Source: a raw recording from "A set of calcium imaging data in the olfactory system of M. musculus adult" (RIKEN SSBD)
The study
In vivo two-photon GCaMP imaging of the adult mouse olfactory system, comparing activity during different kinds of nasal airflow and during odors at several dilutions. The collection holds many trials; this one was not chosen for what it shows and may be uneventful.

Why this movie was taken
It is one trial of a guaiacol/acetophenone series recorded with continuous or periodic airflow (one artificial sniff per 0.6 s). Here the labels indicate acetophenone 1:100 with continuous airflow; the odor itself may be pulsed. The signal is from olfactory bulb mitral/tufted cells, inferred to be their dendrites in glomeruli; the GCaMP variant is not recorded. Both panels show the same 509 x 24 µm strip (0.66 µm per pixel). Top: gray fluorescence, lightly smoothed. Bottom: blurred dF/F against the mean of 47-52 s: black no change, red +30%, yellow +80%, white +150% or more, blue -25%, cyan -50%. The 207 frames are 0.106 s apart, each the mean of 3 scans, covering 47.0-68.8 s of a 76 s recording. Stimulus times are not recorded; onset near 54 s is inferred from other sampled trials of the series. Motion and bleaching are not corrected.

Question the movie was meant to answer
Does fluorescence change along the strip around the inferred odor time under continuous airflow, and if so where, in which direction and with what time course?

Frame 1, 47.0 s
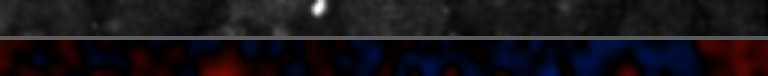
Mitral and tufted cells, the output neurons of the olfactory bulb, each send a primary dendrite into a single glomerulus, where olfactory sensory axons carrying one receptor type excite it. Periglomerular and short-axon cells inhibit those tufts and link neighbouring glomeruli, so an odor can raise activity in some and suppress it in others. GCaMP reports the calcium that enters as the dendrites depolarise and spike, trailing the electrical activity. Mouse glomeruli are typically 50-100 µm across, so this 509 µm strip probably cuts through several. Sensory neurons also respond to airflow itself in other work; steady flow removes the sniff rhythm that normally packages input, so the trial asks what acetophenone adds without that rhythm.

For now the dendrites appear to be at rest, about 7 s before the inferred odor onset. The neuropil is dim and mottled, with faint darker gaps that may be glomerular borders, and one compact structure roughly 10 µm across is far brighter, perhaps a soma or thick dendrite with high GCaMP content or resting calcium. Its brightness is not a response: dF/F there is near zero. Elsewhere dF/F departs only weakly from baseline in both directions, in patches that could be spontaneous activity, noise or slight tissue movement.

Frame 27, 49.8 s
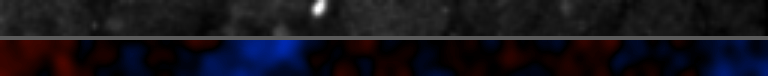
One glomerulus-sized group of mitral/tufted dendrites swings up and then down in calcium, well before the inferred odor onset. The brighter neuropil patch beside the compact bright structure first brightens by about 10-15% for 0.3 s at 48.1-48.3 s, returns to baseline by 48.4 s, then dips twice by about 10%, at 49.3 s and at 49.7-49.9 s, with a brief return between. The swings stop short of the bright structure, which neither moves nor dims, so sideways tissue movement is unlikely, although a small local focus shift remains possible.

Small rises and falls around the same mean suggest that these dendrites are not silent: they probably carry some ongoing activity, perhaps their own bursts or input driven by airflow. A pause in sensory input or a bout of periglomerular inhibition could cause each dip, with calcium clearance and GCaMP unbinding setting how quickly the signal falls; the movie cannot separate these causes. The far end of the strip also wavers above and below baseline, ending low, while most of the remaining neuropil only flickers. The baseline is therefore unsteady without odor, so a later suppression must exceed or outlast these dips to count as a response.

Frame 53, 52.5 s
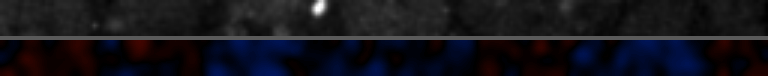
The mitral/tufted dendrites are still fluctuating around their baseline before the inferred odor onset, with no sustained rise or fall. The patch beside the compact bright structure recovers from its dip by 50.0 s, is slightly above baseline at 50.5-50.8 s, low at 51.1 s, raised at 51.5 s, and low again at 52.1-52.5 s, by about 10% at most. The earlier dips therefore look like part of a recurring, irregular fluctuation.

The swings stay local: a second patch, toward the far end, is also slightly low near 51.1 and 52.5 s, but is slightly raised near 52.0 s, when the first is falling. The first patch wavers two to three times as much as most neighbouring tufts, does not follow the bright structure, and wavers by a similar amount in two other continuous-airflow trials of the same strip. Bursts of dendritic activity particular to that glomerulus are therefore more likely than noise or a focus shift; external tufted cells burst spontaneously in slices (PMC8664379). No breathing-like rhythm is detectable in any tuft, as expected if steady airflow has removed it.

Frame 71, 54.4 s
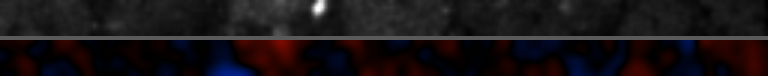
The mitral/tufted dendrites show no clear odor response as the inferred onset of about 54 s passes, and one glomerulus-sized patch only wavers upward. Beside the compact bright structure, the neuropil moves from about 10% below baseline near 52.3 s to baseline by 53.0 s, dips again at 53.3-53.4 s, then stays mildly raised from 53.7 to 54.4 s, by about 2-7%. This is no larger than its earlier positive swings, though a little longer, and it begins slightly before the inferred onset, so acetophenone is an unlikely trigger unless that timing is wrong. A spontaneous run of dendritic bursts, or a little more airflow-driven input, could raise calcium this slowly.

A small tissue shift is the main alternative, since at 54.4 s a compact decrease appears at the patch's edge beside the increase; the bright structure, however, stays in place to within a fraction of a micrometre. The second patch, toward the far end, drops again by about 5% at 53.5-53.8 s and returns near baseline by 54.1 s, so the two patches still fluctuate separately.

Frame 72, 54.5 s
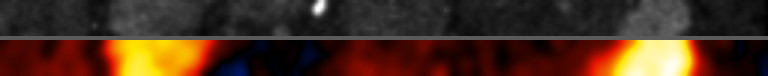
The mitral/tufted dendrites of two separate glomeruli now fire strongly and almost together, the first clear candidate acetophenone response. Between consecutive frames, about 0.1 s, calcium jumps from near baseline to roughly +70-90% in a tuft about 55 µm wide at half height, and to about +125-135% in a slightly narrower one, about 45 µm, near the far end. Both emerge as rounded profiles in raw fluorescence, while the compact bright structure neither moves nor dims, so a tissue shift is unlikely.

So steep a rise suggests synchronous sensory-axon input, probably amplified by external tufted cells and dendritic coupling within each glomerulus. The timing fits odor arrival after the inferred onset, although a pressure step from valve switching could also contribute.

Between them, the neuropil is only weakly raised, through weak input or out-of-focus light. The patch beside the bright structure returns to around baseline, so its earlier drift was not the start of this response.

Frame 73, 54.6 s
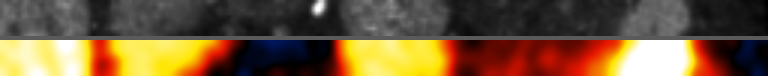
Mitral/tufted dendrites in two more glomeruli join the response about 0.1 s after the first pair, so at least four tufts are now active. The near-end tuft, cut by the strip's edge, jumps from slightly above baseline to roughly +120-150%. A tuft about 65 µm wide, between the compact bright structure and the far-end tuft, rises to about +95%. Of the first pair, the far-end tuft climbs past +150%, while the other reaches about +90-95%.

This staggered recruitment probably reflects differing receptor sensitivity to acetophenone, with each tuft firing abruptly once sensory input engages its external tufted cells. First to start is not always strongest: the near-end tuft has overtaken one of the leaders. Sharp borders fit dendrites confined to single glomeruli.

The weak rise I noted between the first pair may have included the start of this middle response. Neuropil on the other side of the bright structure sits slightly below baseline, possibly through lateral inhibition, but within its earlier fluctuations.

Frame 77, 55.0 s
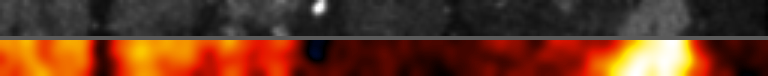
The mitral/tufted response now spreads to more glomeruli even as some of the first four subside, so each tuft follows its own time course. The neuropil I suspected of lateral inhibition, beside the bright structure, instead climbs from slightly below baseline to about +60% by 54.8-54.9 s; that dip was at most a brief prelude. The stretch between the middle and far-end tufts also rises, to about +55% at 54.7 s.

The middle tuft falls from about +95% at 54.7 s to roughly +10% by 55.0 s, and the near-end tuft drops from above +150% to about +50-60%, while the far-end tuft stays near +130% or above. The far-end tuft's early partner settles at about +55%. A common loss of focus would not spare one tuft, and the bright structure holds steady. The dendrites in the middle tuft probably fired a brief burst that ended with the sensory input or with periglomerular feedback inhibition; the far-end tuft, with a larger peak and no matching fall, probably keeps firing. No breathing rhythm was visible before the odor, but with stimulus times unrecorded a single pulse of odor could still account for this first wave.

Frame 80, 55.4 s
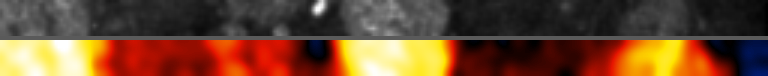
The mitral/tufted dendrites of the near-end and middle glomeruli fire a second strong burst together, while the far-end glomerulus quiets. The middle tuft first slips slightly below baseline near 55.2 s, recovers to perhaps +15% at 55.3 s, then jumps to about +115% by 55.4 s. The near-end tuft rebounds in the same step, from about +30% to about +125%. These two also joined together about 0.7 s earlier, so their first decline was a pause between bursts.

The far-end tuft instead decays from above +150% to about +70%, and its partner in the first pair, on the other side of the bright structure, sinks to about +20%. Selective re-firing, with the bright structure steady, argues against movement and against a single transient. A second pulse of odor reaching the nose could time the pair; breathing is less likely, as no rhythm appeared before the odor. Periglomerular inhibition followed by renewed external tufted-cell bursting is another possibility. One repeat cannot establish a rhythm.

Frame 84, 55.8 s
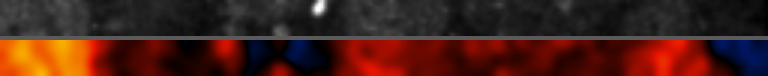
The mitral/tufted dendrites complete a second wave that follows nearly the same sequence as the first. The near-end and middle tufts lead, and within about 0.1 s, at 55.5-55.6 s, the patch beside the bright structure climbs to about +50% while the stretch between the middle and far-end tufts jumps from near baseline to about +40%. Then all four decline together: by 55.8 s the middle tuft has dropped from about +130% to +20%, most of the patch is back at baseline, and the near-end tuft remains near +55%.

The first pair does not re-fire; the far-end tuft simply decays to about +25%. The glomeruli therefore form at least two temporal groups, probably reflecting different receptor input. The repeated order favours a shared pulsing drive over independent bursting, and with no rhythm before the odor, pulses of odor are likelier than breathing to supply it. In other work, many mitral and tufted cells follow fluctuating odor pulses (PMC9145232). A single interval of about 0.7 s, read at 0.1 s sampling, cannot exclude the series' 0.6 s cycle. Rhythmic focus shifts would have to spare the first pair.

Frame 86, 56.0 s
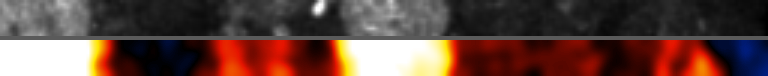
The mitral/tufted dendrites of the near-end and middle glomeruli fire a third burst together, and the middle one strengthens with each burst. By 55.9 s the near-end tuft jumps from about +55% to roughly +150%. The middle tuft climbs from about +20% to about +105%, then to around +150% at 56.0 s, against peaks of about +95% and +130% before. It had nearly returned to baseline, so leftover calcium explains little of this growth; rising odor concentration or stronger recruitment within the glomerulus is more likely.

The patch beside the bright structure again follows about 0.1 s later, reaching about +25% so far. The far-end tuft keeps decaying, to about +15%, but a thin process or small soma only about 5 µm wide at its outer edge brightens in step with the burst, so it is driven separately from that tuft.

This third repeat strengthens the case for a shared pulsing drive. The two intervals, about 0.7 and 0.5 s, average close to 0.6 s, and the 0.1 s sampling can account for part of their difference. In two continuous-airflow guaiacol trials of the same strip, odor-activated tufts also pulse every 0.60 s, only during the odor, so a pulsed odor is the likeliest source.

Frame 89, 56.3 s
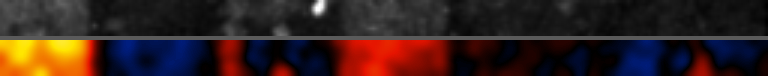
The mitral/tufted dendrites finish their third burst, and again the glomeruli shut down together after peaking in sequence. The patch beside the bright structure peaks near +40% at 56.1 s, when the middle tuft is already falling, then returns to baseline by 56.3 s. The middle tuft drops from about +150% to +25-30% in 0.3 s, while the near-end tuft keeps about +65%. The near-end tuft, however, fell from a higher peak, estimated from raw fluorescence at about +210%, so a similar fractional decay would leave it higher. The unequal residue therefore does not show that inhibition is stronger in one tuft or input longer in the other.

The first pair stays out of this wave. The far-end tuft fades to slightly below baseline, leaving only the small profile at its outer edge raised, and its partner, between the near-end tuft and the patch, settles roughly 10% below baseline. That could be lost sensory drive or lateral inhibition after its single transient, but is no deeper than the pre-odor dips of the most variable patch.

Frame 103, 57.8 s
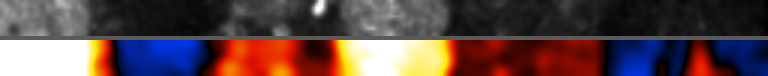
The mitral/tufted dendrites of the near-end and middle glomeruli keep bursting together in a steady rhythm, while the first pair to respond now looks suppressed. Three more bursts peak near 56.6, 57.2 and 57.8 s, 0.6 s apart. The middle tuft reaches about +130-140% each time and falls to about +10-20% between; the near-end tuft passes +150% and never drops below about +55%, as expected if its larger transients decay only partway in each short pause. The patch and stretch beside them follow each burst, about +35-45% and +20-30%, less than in the first two waves.

So regular a rhythm, absent before the odor, points to odor delivered in 0.6 s pulses rather than to residual breathing. With periodic airflow, some of these same glomeruli pulse every 0.6 s even before odor, which they do not do here.

Meanwhile the partner of the first pair, beside the near-end tuft, deepens from about -10% to -15 to -20% and stays low through both bursts and pauses. This outlasts the pre-odor dips. Lost sensory drive is a strong candidate: in other work, suppressed mitral/tufted calcium was nearly always accompanied by reduced glutamate input (PMC8059884). Lateral inhibition or bleaching could add to it. The far-end tuft also dips, except for the small pulsing profile at its edge.

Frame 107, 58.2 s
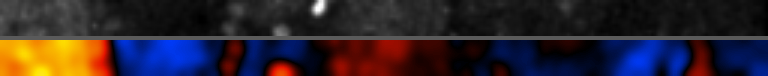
The mitral/tufted dendrites end another burst, and the lagging glomeruli follow the middle one down. The middle tuft falls from about +135% to +10% in 0.4 s, losing some 40% of its signal every 0.1 s late in the decline, which fits a near-complete stop in firing followed by calcium clearance and GCaMP unbinding. The patch beside the bright structure and the stretch beyond the middle tuft still rise to about +45% and +27% at 57.9 s, then reach or dip slightly below baseline. Their recruitment is thus holding steady, though below that of the first wave. The near-end tuft keeps about +65%, having started from a higher peak.

Within the patch, a rounded profile roughly 15 µm across stays near +30-35% after its surroundings fall. It may be a juxtaglomerular soma, where calcium would clear more slowly than in fine dendrites.

The first pair's near-end partner holds about -20% through burst and pause, so its decrease is sustained rather than clearly burst-locked. Lost tonic sensory input fits that better than inhibition recruited afresh by each burst, although steady inhibition cannot be excluded.

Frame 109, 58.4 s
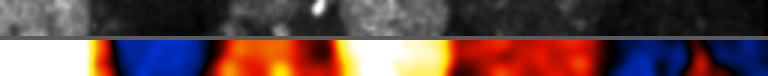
The mitral/tufted dendrites fire another burst in the established order, so the drive has not visibly weakened more than 4 s after the inferred odor onset. By 58.3 s the near-end tuft jumps from about +65% to about +150%, and the middle tuft from about +10% to +75%, reaching roughly +140% by 58.4 s. The patch beside the bright structure has barely begun to rise at 58.3 s, and reaches about +45%, with the stretch beyond the middle tuft at about +25%, at 58.4 s. Their lag, now less than one frame, probably reflects weaker or later sensory input that takes longer to engage the local tufted cells.

The near-end partner of the first pair stays near -17% between these active neighbours, so the burst is neither a global brightening nor spillover of light. Any inhibition there is not visibly deepened by it.

The bursts since 54.6 s come about every 0.6 s, with deviations that the 0.1 s sampling can largely explain. That favours clocked odor pulses over residual breathing, and the flat, unrhythmic baseline before the odor argues against a mislabelled periodic-airflow trial.

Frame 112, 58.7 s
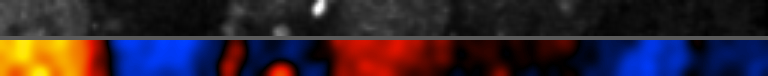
The mitral/tufted dendrites end this burst in the usual order, and both tufts that responded first now lie below their pre-odor baseline. The middle tuft is already falling at 58.5 s, while the patch beside the bright structure and the stretch beyond the middle tuft hold near +40% and +30%. By 58.7 s the middle tuft is down to about +20%, the stretch is near baseline and most of the patch is at or slightly below it, its putative soma again staying raised. The near-end tuft retains roughly +65%, repeating its decay from a higher peak.

The far-end tuft sinks from about -10% to -20%, and the small profile at its edge fades with the burst, as it has after earlier ones. Having begun with the strongest calcium rise, this tuft probably went from excitation to lost sensory drive, as its receptors desensitised or their axons stopped firing; lateral inhibition is the alternative. Its near-end partner deepens only slightly. Because the dips grow as the neighbours quiet, part of this may simply be fading out-of-focus light. The same two tufts sink in this way in a periodic-airflow acetophenone trial, so chance drift is an unlikely cause.

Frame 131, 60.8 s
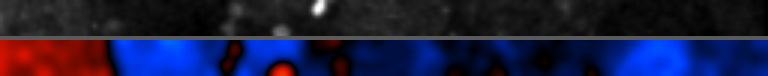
The mitral/tufted dendrites fire three more full bursts, then enter the deepest pause since the response began. At 59.1, 59.7 and 60.3 s the near-end tuft exceeds +150%, the middle tuft reaches about +130-135% and the patch beside the bright structure about +45-60%, with near-complete shutdown outside the near end between them. The last burst is as strong as those before it, so the drive stops rather than fades; it is the tenth since 54.6 s.

By 60.8 s no new burst has arrived, and the near-end tuft has dropped to about +20% within 0.4 s. Its earlier plateaus between bursts are explained by the next burst arriving before its larger transient had cleared, without any persistent input. The middle tuft dips to about -10% and most of the patch to about -15%, but not its putative soma. The end of the odor pulses would cause this most simply; lingering inhibition or adapted sensory neurons could deepen the dips below baseline. The first pair stays near -25%, so its decrease outlasts the neighbours' bursts.

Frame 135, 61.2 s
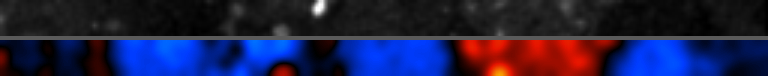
The mitral/tufted dendrites of the stretch between the middle and far-end tufts now fire on their own, breaking the established order. From around baseline at 60.8 s, calcium rises at 60.9 s to roughly +30-40% by 61.0-61.1 s across about 90 µm, possibly more than one glomerulus, then begins to fall. A compact focus, perhaps a soma or thick dendrite, reaches about +65%.

The middle tuft meanwhile sinks to about -20%, and the near-end tuft loses its remaining signal, ending near baseline. The stretch therefore does not simply follow those leaders or receive their light. The burst comes about 0.7 s after the last shared one, close to when another pulse would fall, so its receptors may still be driven by a final pulse that no longer engages the leaders. Its cells could also rebound as odor or inhibition fades. A step in airflow or pressure as odor delivery ends is another possibility, because this stretch responds to airflow alone in periodic-airflow trials. The first pair stays near -25%.

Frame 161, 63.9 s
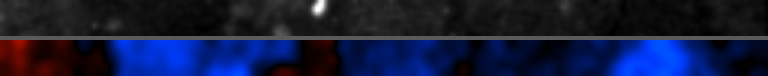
The mitral/tufted dendrites have stopped bursting, and the glomeruli now recover at different rates. The stretch beyond the middle tuft returns to baseline by 61.5 s and stays there, so its solo burst was the last of the series; no tuft shows another for more than 2 s. The odor pulses have therefore probably ended.

The middle tuft stays near -20 to -25% until about 62.5 s, then climbs to roughly -10% by 63.5-63.9 s. Bleaching would not reverse, so fading inhibition or recovering tonic input is more likely. Of the first pair, the near-end partner remains at about -20% and the far-end tuft at about -25%; uniform bleaching fits poorly beside near-baseline neighbours. The far-end tuft also loses most of its earlier flicker, as expected if its spontaneous or airflow-driven activity has been silenced. The putative soma decays slowly.

The near-end tuft drifts up to about +5-10% by 63.9 s, too gradual for its earlier bursts; spontaneous or airflow-driven firing, or traces of odor, could explain it.

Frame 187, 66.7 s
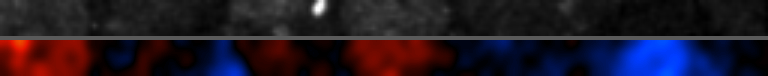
The mitral/tufted dendrites of one early responder recover from their long suppression, while those of its partner do not. The tuft beside the near-end tuft climbs from about -20% at 63.9 s to near baseline by 66.3 s, whereas the far-end tuft stays near -25%, with hardly any flicker. I had treated these decreases as one shared effect, but they now separate. In the tuft that recovers, reversal rules out bleaching as the main cause and fits slowly fading inhibition or sensory axons regaining tonic, airflow-driven input. The far-end tuft showed the largest first rise, so its receptors may be more deeply adapted or still bound by odor.

The middle tuft continues its recovery past baseline, reaching about +5-10% from 65.4 s. The near-end tuft holds its mild rise, near +5-10%, then brightens to about +17% on average at 66.7 s. Neither resembles the earlier bursts; returning spontaneous activity, traces of odor carried by the steady flow, or slow focus drift could explain both. The patch beside the bright structure swings above and below baseline, much as it did before the odor.

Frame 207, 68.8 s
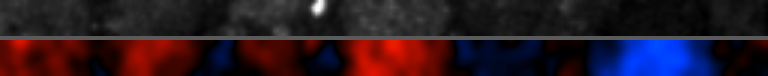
The mitral/tufted dendrites of two formerly suppressed glomeruli now rise above their pre-odor level, while the far-end tuft stays suppressed as the movie ends. The middle tuft dips to about +5% near 67.0 s, then climbs to roughly +20% by 68.0 s and holds. The near-end tuft's neighbour, at about -20% for several seconds, climbs past baseline to around +13% by 68.8 s. Fading inhibition alone should only restore baseline, so this overshoot suggests stronger tonic, airflow-driven input, lingering odor, or rebound excitability. In a periodic-airflow acetophenone trial, the middle and near-end tufts keep responding to each sniff after the odor, more strongly than before it, which fits lingering odor or heightened sensitivity; there the neighbour stays suppressed. A slow focus shift could also contribute here, although the bright structure holds steady.

The near-end tuft and the patch beside the bright structure only waver, mildly raised, and no tuft resumes large bursts. The far-end tuft remains near -25%, about 12 s after it first fell below baseline. It sinks after its strong responses in the other trials of this strip too, so lasting loss of sensory drive or selective inhibition is more likely than a local loss of focus.

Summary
Mitral and tufted cells send dendrites into glomeruli, where sensory axons excite them and local interneurons restrain them; GCaMP reports the resulting calcium. From 47 to 54.4 s, the dendrites only fluctuated locally, with no rhythm. At 54.5 s, two separate glomerulus-sized tufts, the far-end tuft and the near-end tuft's neighbour, rose abruptly, and the near-end and middle tufts joined at 54.6 s.

The first pair gave one transient, then sank to about -20%. The near-end and middle tufts instead burst together ten times until about 60.4 s, regularly every 0.60-0.61 s. The patch beside the compact bright structure and the stretch beyond the middle tuft followed by up to about 0.2 s in the first wave and 0.1 s or less later. The tenth burst was as strong as those before it; then bursting stopped, and the stretch fired alone near 61.0 s. The middle tuft dipped, recovered and, with the near-end tuft's neighbour, ended above baseline, while the far-end tuft stayed suppressed. Pulsed sensory drive, and its loss in the strongly driven first pair, probably explain most of these differences, with interneuron inhibition contributing.

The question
Largely answered. Fluorescence clearly changes, by place, direction and time: at 47.0 s it only flickers, while at 54.6 s four tufts are raised by about 90% to more than 150%. At 56.3 and 58.7 s, the near-end and middle tufts remain raised between bursts, while the first pair changes from slightly below baseline to clearly negative. At 68.8 s, the far-end tuft alone remains strongly low.

The onset fits acetophenone, and steady landmarks argue against sideways movement. Other trials of the same strip support the label: with periodic airflow several glomeruli pulse every 0.6 s before odor, whereas here and in two continuous-airflow guaiacol trials they do not. Stimulus times are unrecorded, there is no odor-free control, and focus drift and bleaching are uncorrected.

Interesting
1. Bursting occurs under continuous airflow. The regular 0.6 s cycle appears only during odor, in acetophenone and guaiacol trials alike, so pulsed odor is the likeliest driver; residual breathing and a mislabelled periodic trial fit poorly. In other work many mitral and tufted cells follow odor pulses (PMC9145232). Recording odor concentration and nasal pressure, and pulsing clean air, would settle it.

2. The first tufts to respond become suppressed, yet under continuous airflow guaiacol 1:1000 makes these same two burst with every pulse, so they can follow the rhythm. The acetophenone suppression recurs with periodic airflow, where the near-end tuft's neighbour also loses its response to airflow. That points to silenced sensory input, as in depolarization-induced silencing of receptor neurons (PMC7198493); suppressed mitral/tufted calcium elsewhere nearly always came with reduced glutamate input (PMC8059884). Lateral inhibition remains possible. I am confident that the suppression is biological, and less sure of its cause. Dilute the odor, which should restore repeated responses, and image sensory axon terminals.

3. The patch and stretch lag the leading tufts, yet the stretch later bursts alone. This suggests separate receptor input rather than passive following, though rebound or an airflow step is possible. I am fairly sure of the lag and less sure what the solo burst means, as it was seen once. Faster imaging over repeated trials, with glomerular boundaries mapped, would test it.

